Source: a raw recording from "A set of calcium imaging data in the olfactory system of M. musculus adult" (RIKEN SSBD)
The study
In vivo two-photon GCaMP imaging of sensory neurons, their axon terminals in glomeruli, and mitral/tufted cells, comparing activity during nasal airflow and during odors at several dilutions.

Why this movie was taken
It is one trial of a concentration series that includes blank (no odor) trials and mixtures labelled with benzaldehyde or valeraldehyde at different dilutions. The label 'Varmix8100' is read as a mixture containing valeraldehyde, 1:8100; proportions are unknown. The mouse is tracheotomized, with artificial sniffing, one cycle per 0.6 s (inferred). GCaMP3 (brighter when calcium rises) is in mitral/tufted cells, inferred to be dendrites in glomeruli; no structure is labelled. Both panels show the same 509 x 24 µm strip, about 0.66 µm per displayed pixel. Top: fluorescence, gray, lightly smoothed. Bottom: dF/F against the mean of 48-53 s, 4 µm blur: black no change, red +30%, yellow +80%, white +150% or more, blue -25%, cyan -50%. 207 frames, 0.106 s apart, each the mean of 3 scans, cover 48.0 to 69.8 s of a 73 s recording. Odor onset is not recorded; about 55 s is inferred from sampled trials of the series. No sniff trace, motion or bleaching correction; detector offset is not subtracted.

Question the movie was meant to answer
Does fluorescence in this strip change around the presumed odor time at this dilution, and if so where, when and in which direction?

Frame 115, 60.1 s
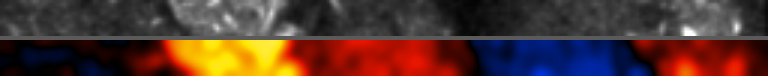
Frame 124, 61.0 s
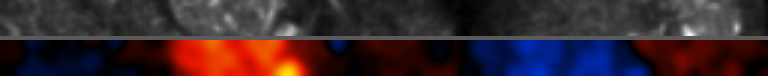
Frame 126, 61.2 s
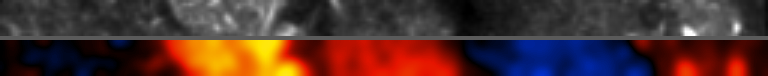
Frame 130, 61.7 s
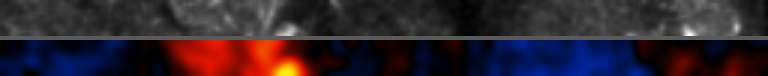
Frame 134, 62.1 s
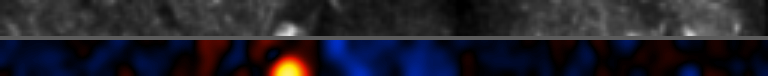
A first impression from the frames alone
The border cell brightens faster just as the glomerular tufts collapse. Seen: it held near +75% up to 61.7 s, then reached about +95% by 62.1 s and about +115-120% near 63 s, while the strongest glomerulus fell from +25% to rest. Passive integration of the same excitation would predict slowing or decay here. Inference: an odor-offset response, release from inhibition supplied during the odor, or rebound firing. Known, as cited in the summary: some juxtaglomerular neurons respond at odor offset. One trial cannot separate these.

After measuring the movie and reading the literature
A slow border cell jumps near odor's end
In the mouse smell center, one cell beside a glomerulus brightened slowly and then faster at about the time the odor seemed to stop, but this happened in only two of five trials (one of them labelled no-odor), so it is not shown that the odor's end caused it.

One cell on the edge of the strongest glomerulus brightens slowly and then faster near the presumed end of the odor. The jump occurs in 2 of 5 trials, this one and the nominal blank, and not convincingly in the other three. Whether odor offset causes it was not testable: no movie here varies the duration, and no repeat of 1:8100 or valve record is available.

What is seen is solid. The tufts jump at 55 s, while the cell begins its main climb about two seconds later. The climb slows to about 15 %/s, then reaches about 87 %/s as the left glomerulus falls to rest, peaking near +220%. The first reader's percentages were lower because they came from the blurred panel. The acceleration is the largest slope change of the active period in all 72 choices of region and window, here and in the blank. Light from the glomerulus cannot make it, since that light is falling. A simulated sideways shift gives far too little, and keeping every third frame preserves it. Focus change was not measured, and the cell is cut by the strip's edge.

The cause is open. In the blank the left glomerulus is silent, so its collapse is not required. In Bz 1:300 and Val 1:100 another glomerulus collapses steeply at about 61.5 s and the cell does not jump, so collapse is not sufficient either. This counts against simple release from inhibition, and against my first-draft idea that a clean ending gates the jump. The blank is also not free of stimulus: a different glomerulus switches on at 55 s and declines before 62 s, so valve flow, solvent or leftover odor may matter.

An offset component on a slow ramp remains the leading account, at about 45%. A delay from onset or a chance burst is close behind at 35%. This movie was selected for its jump, so the independent evidence is 1 of 4, which a 1.2 s coincidence window would give by chance about a third of the time. Passive integration of the left glomerulus alone is disfavored. Cell type is inferred from the label, not seen.

The nearest paper opened, PMC3578271, already shows juxtaglomerular neurons that follow odor offset and inhibited cells that rebound. What is left as new is small: one cell, already rising, that rises faster near the presumed offset in two trials. The probable source paper was not available. Varying odor duration, repeating blanks with recorded valve times, and blocking GABA receptors would decide it.

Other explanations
1) A fixed delay from onset, or a burst on the slow ramp, falling near offset by chance: about 35%. For: ramp in 5/5 trials, jump in 2/5, the chance figure above, spontaneous excursions (about +20% near 49 s here; swings at 64-70 s in Val 1:900). Against: largest slope change in 72/72 variants in both positive trials. 2) Valve, airflow or solvent response: about 12%. For: it occurs in the nominal blank, where the middle glomerulus also switches on at 55 s. Against: absent in three trials with presumably the same valve sequence. 3) Glial calcium: about 5%; slow ramp for, sub-second jump and inferred mitral/tufted label against. 4) Motion, focus, bleed, clipping or averaging: about 3%; opposed by checks, except that z motion is unmeasured. 5) Passive integration of left-glomerulus excitation alone: disfavored, because the rise quickens as that input falls and also occurs in the blank with that glomerulus silent.

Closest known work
Nearest, passages opened: PMC3578271. Juxtaglomerular OFF neurons shown to follow offset with three odor durations; odor-inhibited neurons resume firing at termination, 4/7 with rebound. Same: calcium rise in single border cells around offset. Differs: 2 s pulses, dye labelling, and duration was tested. Left as new: only a cell already ramping up that rises faster near the presumed offset, in 2 of 5 trials. PMC3610170 (passages opened): awake sniff bursts can mimic offset responses; here a 0.597 s rhythm was measured after 62.7 s in the main movie, consistent with artificial sniffing. PMC4219419 (passages opened): tufted cells with fast on/off kinetics, unlike this ramp. PMC13379368 (passages opened): periglomerular cells analysed in a post-odor window; no matching jump in the passages read. PMC6597857 and PMC6397951: search abstracts only.

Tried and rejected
Neuropil bleed; clipping and repeated frames; in-plane motion by registration and simulation; dependence on region, window or frame subset; a new source entering view (footprint r 0.93 here, 0.91 blank; ramp and step centers differ by about 1 displayed px, so not a proof); necessity of the left glomerulus's collapse; an offset jump in every trial; gating by clean collapse, claimed in my first draft and weakened by a check. Regular derivative peaks were not interpreted, as smoothing can create them. Source paper not found.

